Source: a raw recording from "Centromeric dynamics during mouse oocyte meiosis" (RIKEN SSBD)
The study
The collection holds confocal time-lapses of mouse oocytes in meiosis, made to follow SUMO, PIAS ligases, Sgo2 and PP2A at centromeres, and centromeric cohesion. Sgo2 is a shugoshin, a family known for protecting centromeric cohesin.

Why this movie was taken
It is one of several similar recordings of oocytes expressing Sgo2-SunTag; nobody selected it for what it shows. Left: fluorescence, with Sgo2-SunTag in green and H2B-mCherry (chromosomes) in magenta, a maximum projection of 10 planes 2.5 µm apart. Right: transmitted light, middle plane only. Each panel is 30 µm wide (0.085 µm per pixel), so only part of the oocyte is seen. There are 141 frames about 2.1 min apart, from 0 to 293.9 min; one is missing and black. The starting stage, mouse genotype and any treatment are not recorded. Whole-field jumps are probably microscope re-centring. Projection hides depth, and chromosomes may leave the imaged volume. Images are smoothed, gamma 0.8, with fixed contrast per channel, so weak green signal may be mostly background; bleaching is uncorrected.

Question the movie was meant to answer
Where is Sgo2-SunTag relative to the chromosomes, and do its signal and the chromosome arrangement change over time?

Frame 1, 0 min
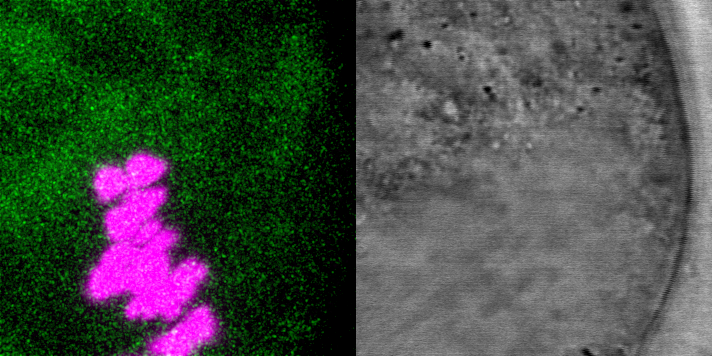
A mouse oocyte in meiosis must separate homologous chromosomes first and sister chromatids only in the second division. From other work, separase cleaves arm cohesin at anaphase I, while Sgo2 recruits PP2A to centromeres, keeping Rec8 cohesin there dephosphorylated and resistant to cleavage [PMC5612927]. Sisters therefore stay paired until meiosis II. The recording asks where tagged Sgo2 sits on these chromosomes and whether its signal changes as they rearrange. SunTag is a repeated-peptide tag usually read out by a fluorescent antibody fragment, so unbound fragment could also contribute diffuse signal.

The oocyte is already past nuclear envelope breakdown: its H2B-labelled chromosomes are condensed into thick, partly separate bodies, gathered in a loose, uneven band with no nuclear outline around them. They lie in smooth cytoplasm that excludes the granules, probably the spindle region, not far from the cortex. This fits prometaphase or early metaphase, with alignment incomplete. The bulky bodies suggest meiosis I bivalents, but the stage is not certain.

Sgo2-SunTag shows no convincing centromeric foci. Its weak signal is grainy and spread through the cytoplasm, somewhat stronger away from the chromosomes, and much of it may be background. Other oocytes of the set show point-like foci on equally bright condensed chromosomes, so H2B display alone would not hide them. Here the grainy cytoplasmic signal could mask foci of similar contrast, so absence from centromeres cannot be concluded.

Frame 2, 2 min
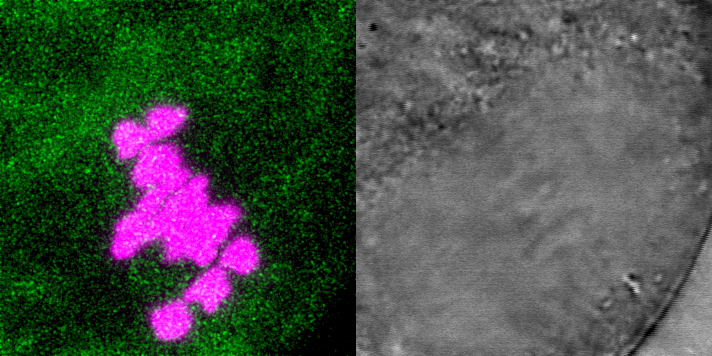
The oocyte remains in prometaphase or early metaphase: no homologues separate, and its chromosomes still form an uneven band rather than a tight plate. Re-centring accounts for most of the displacement and brings another chromosome body into view at one end, so the band extends further than the first frame showed.

Within the band, individual bodies shift slightly against their neighbours. Near that newly exposed end, an elongated H2B mass now appears as two lobes with a narrow gap, while the crowded middle stays largely merged. Probably, kinetochore and microtubule forces are tilting bivalents as they seek stable attachment to opposite poles. A change of viewing angle in the projection could also open such gaps, so this is not evidence of cohesin loss.

Sgo2-SunTag remains diffuse and grainy, without paired foci that persist on the chromosomes. Centromeric enrichment is therefore still undetected, not excluded.

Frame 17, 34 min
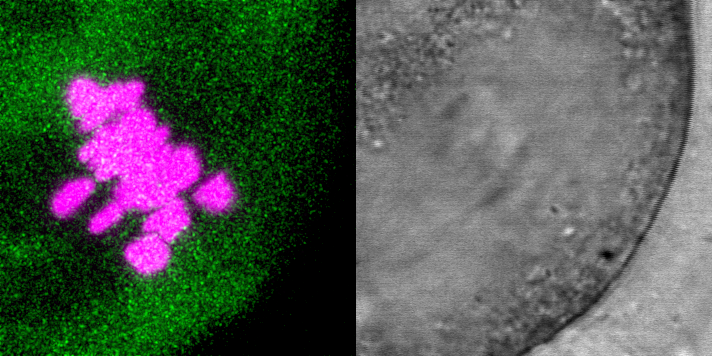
The oocyte is still holding its chromosomes in prometaphase I-like alignment, with individual bodies moving on and off the plate rather than dividing into two sets. The round body at the far end of the band parts from it at 13–17 min, leaving a gap of roughly 1–1.5 µm, and is back in contact by about 21 min. One compact body lies apart on the cortical side from 8 min and stays beside the plate, at times touching it. On the opposite side, an elongated body emerges gradually, then between 29 and 34 min moves almost clear of the main mass, with another projecting parallel to it.

Several bodies and the grooves between them now run across the band, matching faint streaks in the granule-free cytoplasm. This probably marks the spindle axis, with bivalents pulled lengthwise toward opposite poles. The outliers may reflect unbalanced or unstable kinetochore attachments, common in mouse meiosis I; premature separation cannot be excluded without resolving partners, though nothing shows a coordinated anaphase split.

Sgo2-SunTag shows no persistent centromeric foci. Its diffuse signal is weaker on both sides of the chromosomes than in the surrounding cytoplasm, probably because the spindle excludes part of it. A faint band runs along the plate, but its peak lies about 2–3 µm off the middle of the H2B signal, so it need not be on chromosomes.

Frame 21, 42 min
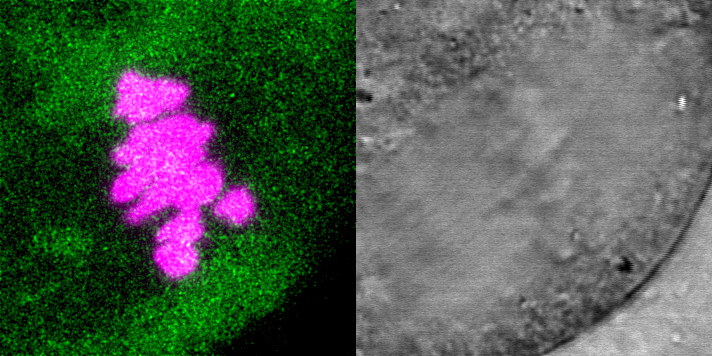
The oocyte is still congressing its chromosomes: the elongated body that had left the plate on the side away from the cortex returns over 34–40 min, closing in by roughly 2 µm and then nearly holding. Its parallel neighbour is also drawn back, and by 42 min both lie against the main mass, still lengthwise along the presumed spindle axis. This reversible excursion favours a bivalent with unbalanced or re-forming attachments over permanent separation, though partners remain unresolved.

The compact body on the cortical side stays outside the plate. A groove near one end of the band, visible at 38 min, is clear again at 42 min, probably a boundary between neighbouring bivalents rather than a split between homologues.

Sgo2-SunTag still forms no persistent chromosomal foci. A faint patch persists in the spindle-side cytoplasm, roughly in line with the bivalents; it could mark a spindle pole, but nothing here identifies it.

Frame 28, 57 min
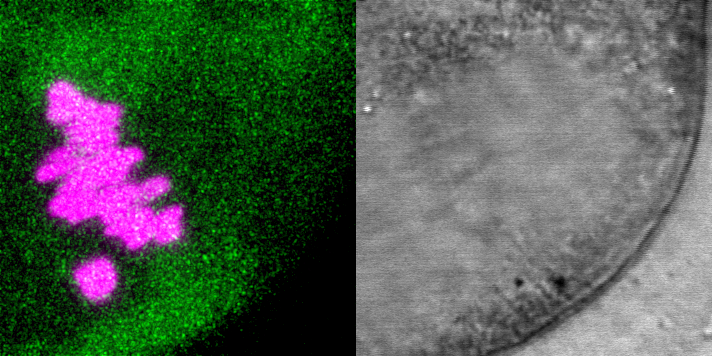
The oocyte is still exchanging chromosomes between its plate and the surrounding spindle. The compact body that had stayed on the cortical side since 8 min closes on the plate between 42 and 46 min and is incorporated into its end by 50 min. Over the same minutes the round body at that end, still touching its neighbour at 46 min, comes free. It is left off the plate on the opposite side, with a gap of roughly 2 µm at 57 min.

The remaining bodies straighten into parallel rods across the band, clearest at 50–55 min, as expected if more bivalents are now under tension from both poles. The round outlier could be a bivalent seen end-on, one with unbalanced attachments, or a univalent; its shape alone cannot decide. One body leaving as another joins argues against anaphase.

Sgo2-SunTag still shows no persistent foci. The faint patch near the presumed pole fades into background, weakening its reading as a spindle pole.

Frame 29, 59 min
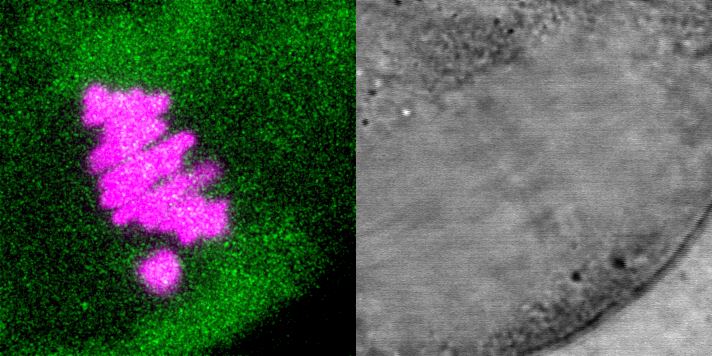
The oocyte is pulling its plate into better register, and no homologues separate. Setting aside re-centring, the elongated body that stuck out on the side away from the cortex at 57 min no longer does so. A long, narrow groove now crosses most of the band beside rods lying parallel to the presumed spindle axis. Neighbouring bivalents are probably stretched lengthwise by opposing kinetochore forces, so the groove more likely separates adjacent bivalents than partners of one bivalent.

The round outlier also shifts about 1–1.5 µm toward the plane of the plate relative to the other chromosomes, but remains detached. Its movement suggests congression, although two time points cannot distinguish this from an oscillation or spindle rotation. The small cortical-side projection is dimmer, probably from a change in depth or tilt rather than chromatin loss.

Sgo2-SunTag remains diffuse, with no paired foci on the rods or the isolated body.

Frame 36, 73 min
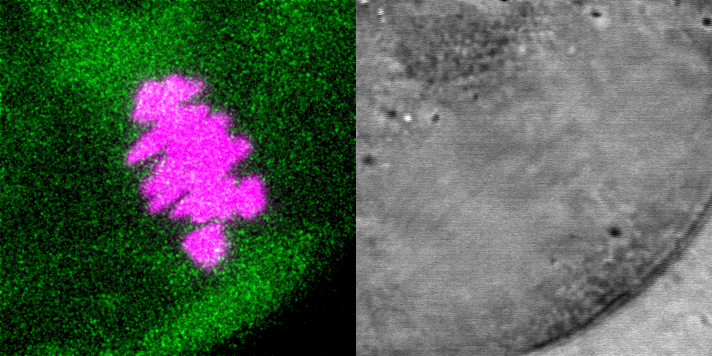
The oocyte is drawing its last detached chromosome body back toward the plate, still in a prometaphase I-like state. The round outlier stays roughly 1 µm off the end of the plate until about 67 min, then closes most of that gap by 69 min and remains in near-contact with its neighbours through 73 min. As it approaches, it becomes more angular and tapers toward the plate. Continued approach favours congression over permanent loss, though contact in projection does not prove that it has bi-oriented.

The plate itself keeps rearranging: bodies at that end splay apart at 67–69 min and close up by 71 min, while by 73 min a pointed rod projects clearly on the side away from the cortex. Attachments are probably still being adjusted, with no coordinated homologue separation. The dim cortical-side projection became a bright rod by 61 min, supporting a depth or tilt change rather than chromatin loss.

Sgo2-SunTag remains diffuse and lower around the chromosomes, without centromeric foci.

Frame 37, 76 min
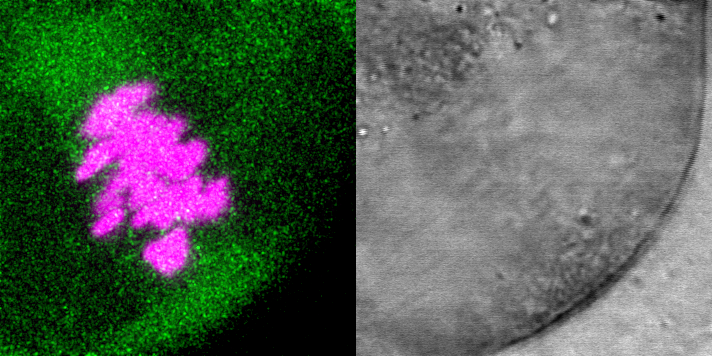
The oocyte is still adjusting bivalents one at a time in its prometaphase I-like plate, and its homologues are not separating as a group. Allowing for re-centring, the clearest change is on the side away from the cortex, near the outlier. Two closely packed rods there have become a long projection with a compact outer lobe, joined to the plate by a dimmer stretch, and the groove beside it has widened. One kinetochore pair is probably being pulled poleward, stretching or tilting its bivalent, but two overlapping chromosomes at different depths would look similar. The dimmer stretch is therefore not evidence of cohesin loss.

The outlier's approach has stalled: it still tapers toward the plate and almost touches it, so incorporation is not shown. The pointed rod seen at 73 min keeps projecting along the presumed spindle axis.

Sgo2-SunTag remains diffuse and reduced around the chromosomes, with only isolated specks, not paired centromeric foci.

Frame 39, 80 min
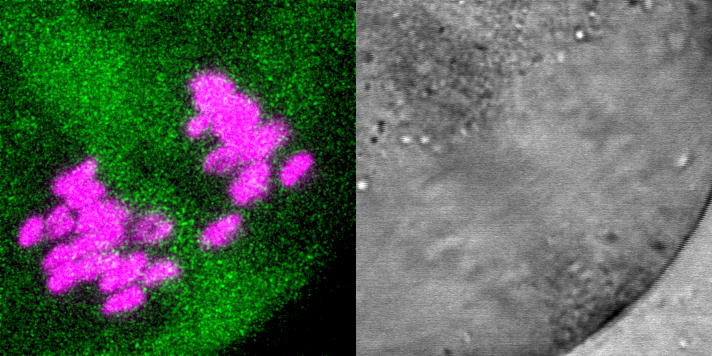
The oocyte has entered anaphase: what looked at 76 min like one crowded plate is splitting along its length at 78 min, and by 80 min two chromosome sets lie about 14–15 µm apart. About half of that distance opens in the last two minutes. The sets part along the axis of the rods, supporting that as the spindle axis. With the earlier bulky bivalents, this fits homologues separating in meiosis I. Probably APC/C has activated separase, which cleaves arm cohesin and lets the tensed bivalents come apart.

Segregation is uneven. One compact body trails the cortical set, a dimmer one trails the opposite set, and others lead. The plate was therefore not fully ordered when anaphase began; other work on mouse oocytes suggests anaphase I needs a critical mass of attached chromosomes rather than all of them [PMC3220673]. The former outlier can no longer be traced, so the laggard need not be it.

Sgo2-SunTag shows no foci on the poleward ends, where mouse centromeres should lead. Its diffuse signal instead forms a band between the sets. A weaker band was already there at 76 min and stays behind as the chromosomes leave, so it is probably equatorial cytoplasm rather than chromosome-bound Sgo2. Centromeric protection cannot be tested here.

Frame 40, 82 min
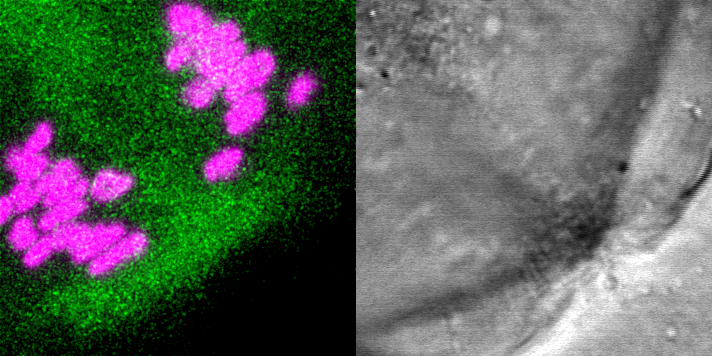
The oocyte continues anaphase, but its homologues now part more slowly. The two sets move from about 14–15 to 17–18 µm apart, a gain of roughly 3 µm against about 7 µm in the preceding interval. The rapid parting after cohesion loss has probably given way to slower spindle pulling and elongation, though without labelled microtubules their shares cannot be separated.

The two laggards also move apart, from about 6 to 9.5 µm, with no visible H2B bridge between them. Each keeps pace with its own set without clearly catching up, so both are probably attached and merely late. The dim laggard is now bright, supporting a depth change rather than chromatin loss.

The cortex beside the midzone now looks angular, with granular cytoplasm gathered at the corner. It could be deforming ahead of polar body formation, but a focus shift could look similar, and no furrow is evident.

Sgo2-SunTag is strongest in this cytoplasm and still shows no centromeric foci.

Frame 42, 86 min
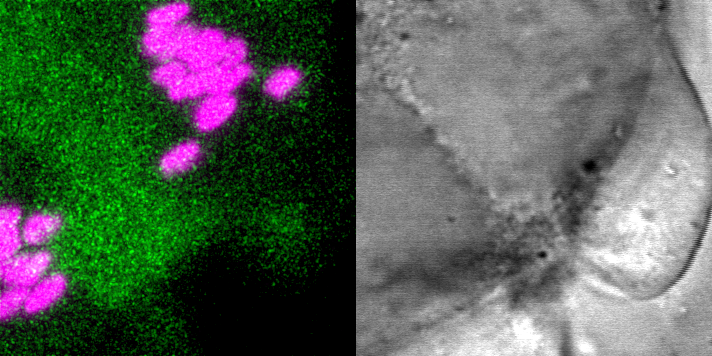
The oocyte has begun to reshape its cortex beside the separating homologues, probably starting first polar body formation. The angular corner seen at 82 min becomes a cleft flanked by rounded bulges by 84 min, and it persists at 86 min, making a focus shift less likely. Weak Sgo2-SunTag signal inside the larger bulge, beside the cortical chromosome set, suggests that it is cytoplasm. In other work, actomyosin contraction at the furrow and weakened cortex beside it drive such protrusions; neither is labelled here.

A straight line of granules now crosses between the sets, perpendicular to the segregation axis and running toward the cleft. It probably marks the division plane, but closure is not shown.

Anaphase continues: the laggards part steadily from about 9.5 to 13 µm, without a visible H2B bridge. The cortical set still spans about 15 µm, with its laggard trailing, so gathering at the pole has not visibly begun, though the edge of the set is close to leaving the field. Sgo2-SunTag remains diffuse, strongest in the cytoplasm flanking the midzone, without persistent centromeric foci.

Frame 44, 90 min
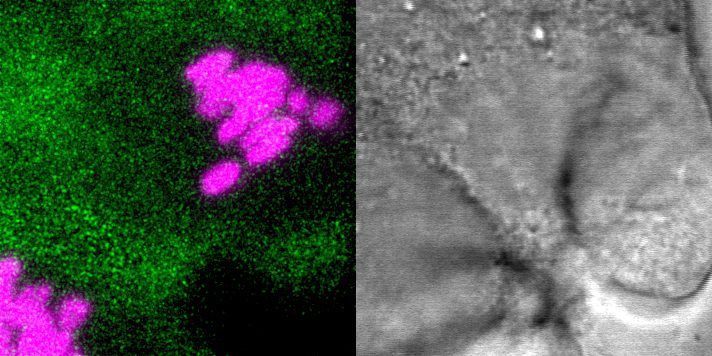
The oocyte continues anaphase, with its homologues still moving apart while the cortex deforms beside the midzone. The trailing bodies separate from about 13 to roughly 16.5 µm at a steady pace, still without a visible H2B bridge, though the opposite set is partly outside the field. Spindle elongation probably contributes.

The cortical set draws in its stragglers: its laggard lies closer behind its neighbour, and a separate body on the flank approaches, dimming as if it changes depth. By 90 min that neighbour shows two parallel lobes divided by a groove. They could be adjacent dyads or splayed sister arms after arm cohesin loss; this view cannot decide.

The larger bulge becomes more granular, and a curved boundary extends from the cleft toward the cortical set. This supports polar body formation, but the granular division line is still broad and closure is not shown.

Sgo2-SunTag remains diffuse, including in the bulge; a bright chromosomal speck at 88 min does not persist.

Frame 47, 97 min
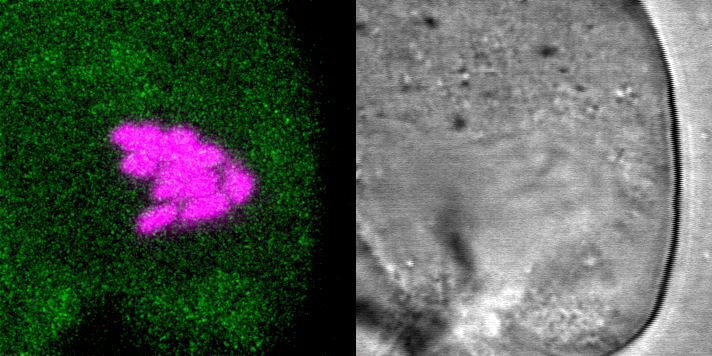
The oocyte is moving from late anaphase I toward telophase, as its homologue sets keep separating and the cortical set packs together. From 90 to 94 min the trailing bodies part by roughly another 5 µm at a steady rate, with no visible H2B bridge. Re-centring then takes the opposite set out of view. The cortical set shrinks from about 14 by 11 µm to 13 by 9.5 µm. Its laggard closes up behind its neighbour, and two flank bodies become one two-lobed body that touches the mass by 97 min. Convergence of spindle microtubules at the pole probably gathers them.

Of the two parallel lobes, one merges with the main mass while the other remains a rod, favouring adjacent dyads over splayed sisters, although tilt could contribute.

The cortex now forms a smooth dome around this set. The curved boundary from the cleft shortens, so it may have been a surface fold rather than a division boundary. The granular line persists, but closure is not shown. Sgo2-SunTag remains diffuse, without centromeric foci.

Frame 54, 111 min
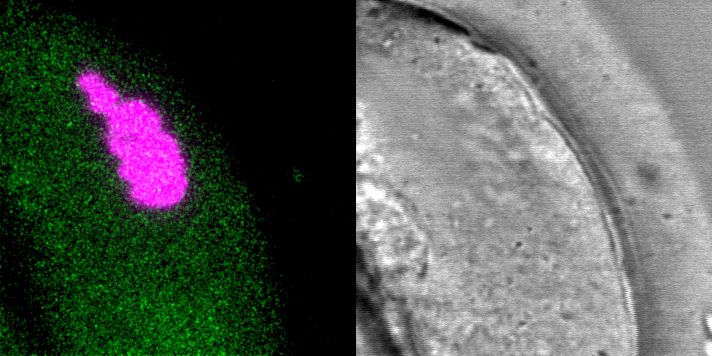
The oocyte is packing the cortical set into a telophase-like mass and turning it to lie along the surface. The set's long axis goes from steeply inclined to the nearest cortex to nearly parallel with it, and the gap narrows from roughly 5 to 1.5–2 µm. Spindle rotation, cortical pulling or reshaping of the lobe could each contribute; without labelled microtubules, none can be singled out.

The lagging rod is drawn in from 99 min and is part of the mass by 109 min, confirming it was late rather than lost. At the opposite end, bodies line up into a two-lobed tail still attached at 111 min. The main mass narrows from about 9 to 6 µm, partly perhaps as it turns edge-on. Its H2B shows no clear decondensation; in other work, mouse oocytes enter meiosis II without interphase.

The cleft now lies behind the set, opposite the domed cortex, consistent with polar body formation, but closure is not shown. Sgo2-SunTag remains diffuse, without centromeric foci.

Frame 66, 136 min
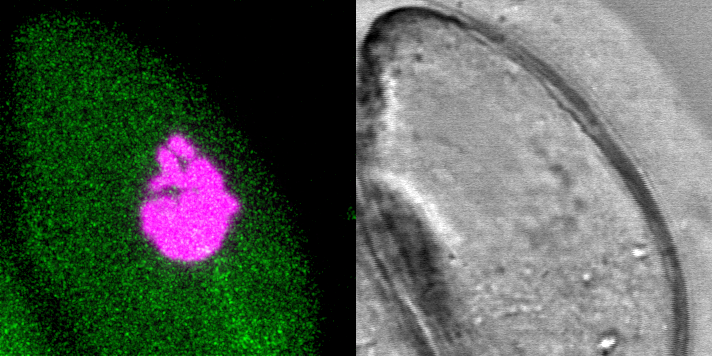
The oocyte keeps its cortical chromosome set as a compact telophase-like mass, which shortens slowly from about 14 µm at 111 min to 12 µm by 128 min and lies within about 1 µm of the outer cortex in projection. It then starts to open out. Between 128 and 136 min the two-lobed tail draws into the mass, which broadens from about 6.5 to 8 µm and draws back to roughly 3 µm from the cortex. A groove cuts in from the side away from the cortex by 132 min, and by 136 min there are small gaps and a pointed projection. Sharp edges argue against decondensation. Dyads are probably loosening as microtubules reorganise for meiosis II, but turning toward a face-on view could contribute, and no plate has formed.

A gap dark in Sgo2-SunTag signal, matching the deep cleft, now flanks the lobe's inner side. The lobe exceeds 20 µm across, which fits the first polar body of a sister oocyte in this set, about 22 by 30 µm, so it is probably the polar body; complete closure remains unproven.

Sgo2-SunTag is strongest in granular cytoplasm beyond the chromosomes, without persistent centromeric foci.

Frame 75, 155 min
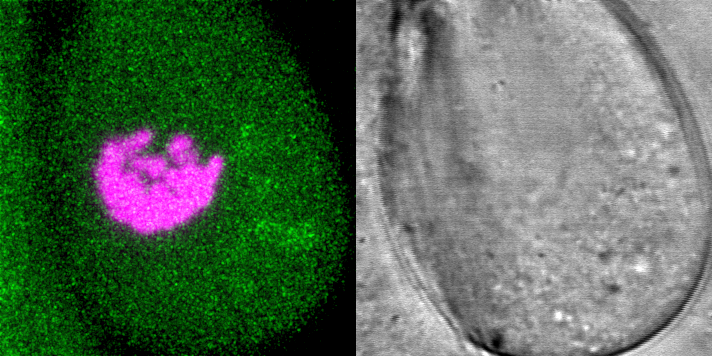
The chromosome set in this probable polar body is unpacking, probably as microtubules reorganise from telophase I into an early meiosis II-like array. Little changes until 139 min. By 143 min the tapered end has split into two rods, which spread apart while gaps open at their bases. By 155 min the set is a broad bowl, widened from about 8 to 11 µm, with rods projecting into granule-free cytoplasm. In other work, prometaphase II chromosomes spread around a growing microtubule mass, which could explain the hollow. Continued emergence of separate rods supports loosening of dyads, although tilt may contribute; no plate has formed.

The set also recedes from the outer cortex, its gap growing from roughly 3 to 9–10 µm, through movement of the chromosomes or reshaping of the cell. The cell now has an ovoid outline more than 25 µm long, still in keeping with a first polar body; closure is unproven.

Sgo2-SunTag remains diffuse, brightest in cytoplasmic patches, without persistent centromeric foci.

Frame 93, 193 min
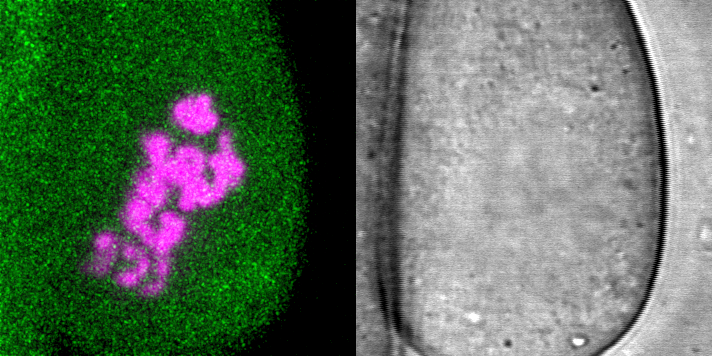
The chromosomes in this probable polar body spread into a prometaphase II-like state. The bowl opens into a crescent by 162 min and a band by 174–181 min, lengthening from about 11 to 17 µm. A looser second row shows alongside, but the rows never part as two sets, arguing against anaphase II. The band then tilts, and between 187 and 193 min it breaks into separate bodies: one compact body clears the end and dim, curved ones trail at the other. Growing microtubules are probably pushing dyads apart while kinetochores lack stable bi-orientation. Turning a disc from edge-on to oblique could exaggerate this. Some curved bodies may be dyads with open arms, but sisters are unresolved.

The cell flattens against its neighbour, presumably the oocyte, and a double membrane line now runs between them through the visible plane; full closure lies partly outside view.

Sgo2-SunTag becomes more even in the cytoplasm. Pale specks at the band's outer-cortex end around 168–181 min lie where a bright cytoplasmic patch overlaps the band, and they never resolve into paired foci. In a sister recording the oocyte's chromosomes regain clear foci as its set opens, while those in its polar body carry few or none, so their absence here says little about the oocyte's own centromeres.

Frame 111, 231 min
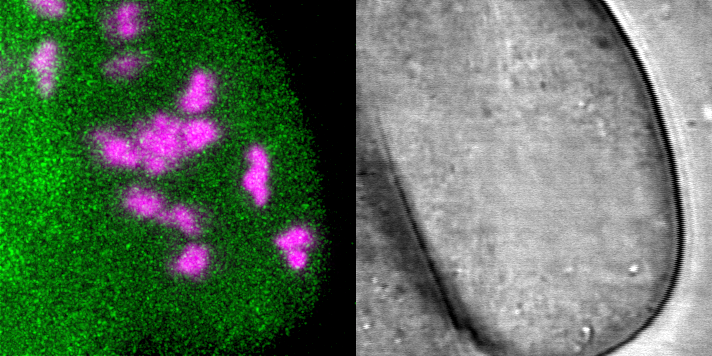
The probable polar body is losing its organised chromosome set instead of forming a metaphase II plate. The band breaks into small bodies, some ringing a hollow at 199 min, and regathers into a loose cluster about 14 µm wide at 206 min. It reopens by 212 min, then scatters abruptly: its extent rises from roughly 18 to 27 µm by 218 min, and expansion is slower afterwards. By 231 min a few bodies still cluster centrally, while others lie far apart, one about 1.5 µm from the outer cortex. The bodies stay condensed.

This weakens the earlier reading of ordinary prometaphase II. A disorganised or multipolar spindle could disperse dyads, as could premature sister separation, since single chromatids cannot hold bipolar tension. The outward movement is uneven, without two coherent sets, which argues against orderly anaphase II. About 17–19 bodies can be picked out at 218–225 min, close to the 20 dyads of one mouse set and far short of 40 single chromatids. Several are two-lobed. Overlap lowers any count, but most sisters have probably not parted.

Sgo2-SunTag remains cytoplasmic, without persistent paired foci, so failed centromere protection is only a possibility and not one this count favours.

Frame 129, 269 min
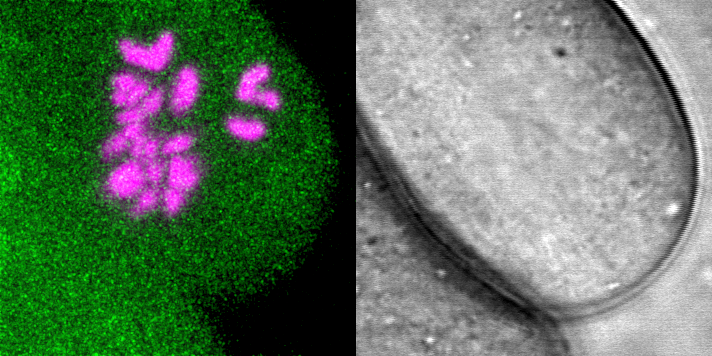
The chromosomes are regathering in this cell without forming a metaphase II plate. A central cluster about 9–10 µm across forms by 244–250 min, with rods radiating from it toward the outer cortex, and outlying bodies join from the far side by 256–262 min. By 269 min the main group is a loose band about 16 µm long, with two bodies still some 5 µm off on the cortical side. Microtubules are probably recapturing dyads around a poorly organised spindle.

One cortical body keeps returning to a V shape. Mouse chromosomes are telocentric, so it is probably a dyad with open arms joined at its centromere, weakening the case for wholesale sister separation; adjacent single chromatids could look similar.

Both ends of this cell have now passed through view, giving roughly 23 by 35 µm. A sister oocyte's first polar body reaches about 22 by 30 µm, so this is most likely a first polar body toward the large end of the range. Disorder here therefore says little about the oocyte's own spindle. An X-shaped mass beyond the boundary at 256 min may belong to the oocyte; it too carries no Sgo2-SunTag foci, although the cytoplasm around it is the brightest in view.

Sgo2-SunTag remains cytoplasmic, without persistent centromeric foci.

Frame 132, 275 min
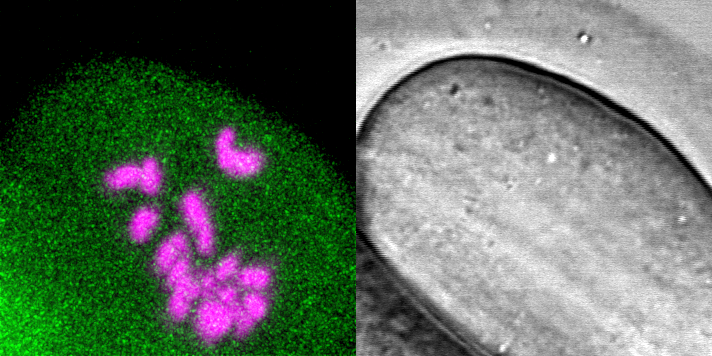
The cell is loosening its chromosome group again, so the regathering at 269 min has not matured into a metaphase II plate. Part of the group's turn is the whole cell rotating. Within it, one end thins out between 271 and 275 min: a compact body comes free, leaving it, a paired body and a long rod beyond a cluster about 10 µm across. Smooth streaks along the cell's long axis, clearer at 273–275 min, may be microtubule bundles, with dyads still being pushed and pulled without stable bi-orientation.

The cortical V-shaped body stays joined as it turns and opens toward a U, supporting a dyad with open arms. The band-end V instead becomes two rods meeting at a narrow waist, so it could be two adjacent chromosomes. The short cortical rod vanishes, returns dim at 273 min and is lost again, probably by moving in depth.

Sgo2-SunTag stays diffuse, brighter in the neighbouring cell's cytoplasm, without persistent centromeric foci.

